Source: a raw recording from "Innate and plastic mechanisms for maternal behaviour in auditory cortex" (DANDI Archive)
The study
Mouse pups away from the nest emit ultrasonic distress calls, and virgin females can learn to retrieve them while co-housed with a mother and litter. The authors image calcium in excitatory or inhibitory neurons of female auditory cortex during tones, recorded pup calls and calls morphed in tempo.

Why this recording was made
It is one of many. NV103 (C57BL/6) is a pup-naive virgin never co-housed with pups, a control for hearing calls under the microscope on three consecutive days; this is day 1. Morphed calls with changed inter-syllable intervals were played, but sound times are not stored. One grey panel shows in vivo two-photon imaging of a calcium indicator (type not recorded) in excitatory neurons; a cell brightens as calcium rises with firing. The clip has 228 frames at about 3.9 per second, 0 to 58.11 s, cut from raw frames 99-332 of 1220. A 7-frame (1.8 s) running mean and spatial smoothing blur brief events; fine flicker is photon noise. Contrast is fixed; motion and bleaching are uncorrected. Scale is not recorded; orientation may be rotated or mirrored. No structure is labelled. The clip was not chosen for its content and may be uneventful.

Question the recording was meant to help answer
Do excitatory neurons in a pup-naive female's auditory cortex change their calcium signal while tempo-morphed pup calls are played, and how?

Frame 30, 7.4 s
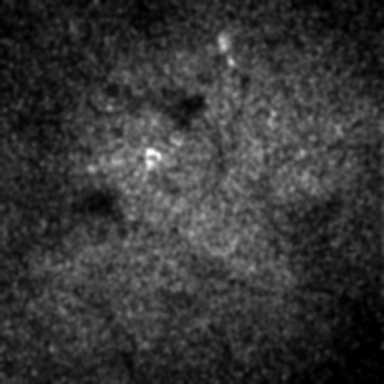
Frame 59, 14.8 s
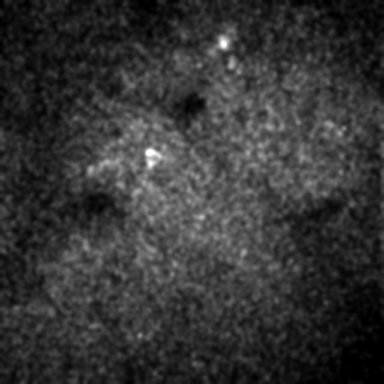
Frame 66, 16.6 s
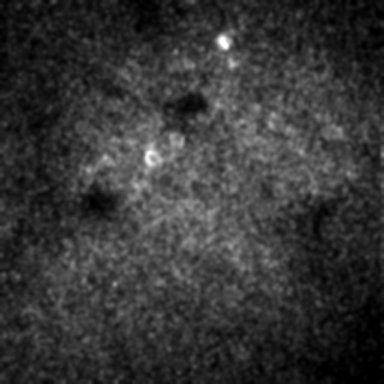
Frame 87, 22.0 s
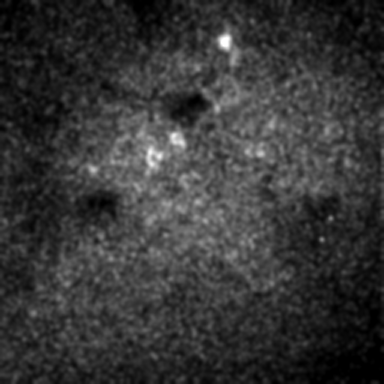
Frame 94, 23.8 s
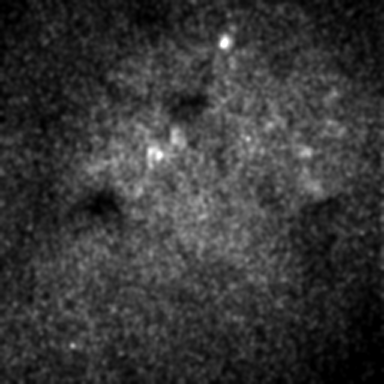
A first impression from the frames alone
Two well-separated structures repeatedly brighten together but sometimes part company. Seen: both rise near 8-9, 17, 21-22, 30 and 49 s. The spot fades while the neuron stays high near 23-25 s, and the spot stays raised while the neuron returns to rest near 33-36 s. The brightest neuron, right beside the small neuron, shows no matching change in total signal. Inference: partial coupling could mean shared drive to two cells, a soma and a process with some shared input, or a shared brain-state signal. A pure focus shift does not easily explain the separations. A mixture of calcium and small depth movement remains possible. The pattern is clear, but its cause is unknown.

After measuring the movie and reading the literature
Two separated cortical structures repeatedly brighten together
In the auditory cortex of one pup-naive mouse, a small neuron and a bright spot some distance away brightened together in 10 of the neuron's 14 events across two one-minute recordings, while the spot sometimes also stayed bright on its own; why they are linked is untested.

The small neuron between the brightest cell and the upper vessel-like gap, and the bright spot beyond the gap, brighten together. In the main movie their traces correlate at 0.70 with no measurable lag; 4 of 6 neuron peaks have a spot peak within a second, against 1.4 expected by shifting one trace. In the other recording of the same field, on the same day, 6 of 8 do, and the correlation is 0.50 overall and 0.69 in still frames. The brightest neuron, beside the small one, does not join in.

Three needed tests cannot be run: which cells these are, when sounds came, and what the mouse was doing. The mechanism is therefore inference throughout.

One of the reader's two separations stands. At 33-36 s the neuron is at rest and the spot stays well above its resting level, with little motion; a similar case occurs at 26.4 s in the second movie. The other, the spot fading at 23-25 s while the neuron stays high, falls during movement and a field-wide brightening, and its counterpart in the second movie also falls in moving frames. I do not claim that the neuron acts without the spot.

Could processing have made this? The running mean lengthens events and hides lags, but does not link places 107 pixels apart. Display clipping compresses the spot; unsaturated pixels still give 0.66. Focus does alter the spot, particularly in the second movie, but the coupling is strongest in still frames, reaching 0.76. Axial position was never measured, so some depth effect remains possible. The excerpt is one minute per recording, and the coupling is uneven within it.

Several measurements weaken the result: r falls to 0.49 after ten image components, the blind region scan gave only 0.42, and in the second movie over all frames the spot and its neighbouring bead correlate more strongly than the pair.

The best reading is real calcium activity in two structures with partly shared drive, about 55%. One neuron's soma and process is the main rival, about 22%; no correlated path joins them, and the spot has events of its own, unlike the tuft dendrites in PMC6974354. The authors' note of no call-responsive neurons in this session and region weighs against sound, without excluding it.

This is ordinary. Correlated groups with a small stable core are described in mouse auditory cortex (PMC6968873), and a day-2 movie of this mouse has pairs up to 0.86. What is left is one pair, in one animal on one day. The source paper's full text was not accessible.

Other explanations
1. Soma and a process of one neuron, possibly with a second cell overlapping the spot (about 22%). For: zero lag, specific pairing; a beaded strand runs down from the spot; neuron-alone events are not established. Against: no correlated path joins the two, and the spot has events of its own, whereas in V1 layer 5 almost all tuft transients appear in proximal compartments (PMC6974354). The strand bead beside the spot does not follow it in the main movie (r=0.02) but does in the second (0.61-0.67). Needs a depth stack; not testable.
2. Field-wide brain state (about 8%). For: r=0.55 of each trace with the field mean; a few places co-vary weakly. Against: 0.62 after removing field brightness; the brightest neuron does not follow. No pupil or movement record.
3. Sound-evoked drive to both (about 7%). For: calls were played; weak autocorrelation bump at 8-9 s. Against: in the second movie the bump is at 5-6 s; the authors' note says no pup-call-responsive neurons in S1-R1. Sound times are missing, so not excluded.
4. Depth movement or processing (about 8%). For: spot shape and the bright neuron's ring change; spot brightness depends on motion in the second movie; axial motion is a known confound (PMC7318612, abstract only). Against: coupling is stronger in still frames and survives the focus proxy. That proxy is coarse; axial position was never measured.

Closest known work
Nearest opened: PMC6968873 (passages). Spontaneous two-photon imaging in auditory cortex of awake mice finds correlated modules and a small fraction of cells keeping strong correlation over days. Same: selective correlated activity in the same area that recurs across recordings. Differs: GCaMP6s networks over weeks, no sound. Left as new: only this particular pair, in one animal on one day.
PMC6901683 (opened, passages): A1 layers 2/3 and 4; nearby cells have high signal and noise correlations, read as a proxy for functional connection. Differs: tones, visual deprivation.
PMC6974354 (opened, passages): V1 layer 5 soma, trunk and tuft highly coupled; tuft transient frequency about 60% of soma. Bears on the one-neuron rival; there the extra events are somatic, here the spot has its own.
PMC3949116 (opened, abstract passages only): specific, patchy intralaminar connections in auditory layer 2/3; a possible substrate, not tested here.
PMC7318612 (not opened; abstract): axial-motion artefacts.
PMC8354639 (not opened; abstract): estimating signal and noise correlations from calcium data.

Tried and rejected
- Rigid motion, field brightness and image components as the whole cause: r stays 0.49-0.62.
- Slow drift: detrended r=0.63.
- Chance: phase-randomised p=0.0004 and 0.0002 in the two movies; event coincidences above every circular shift. These p values describe slow traces of one minute, so few independent shifts exist.
- Background-only null (207 locations) is lenient because it avoids cells, so structure pairs were added: first of 55 in the main movie; second of 55 in the other over all frames (spot-bead 0.67 is higher), first in its still frames.
- Display saturation: unsaturated pixels give 0.66 and 0.56.
- Neuron-without-spot as a finding: dropped, both cases lie in moving frames.
- A process linking the pair: no continuous path in maps averaged over two movies; a patch near (111,215) recurs but joins neither.
- Lead or lag: best lag 0 in both, unresolved below the 1.8-s running mean.
- Common sound rhythm: autocorrelation bumps differ.
- Positive control: the seed map picks out the lower cell at about (217,202), seen independently.
- A check's registration failed on a function argument; redone in a check.

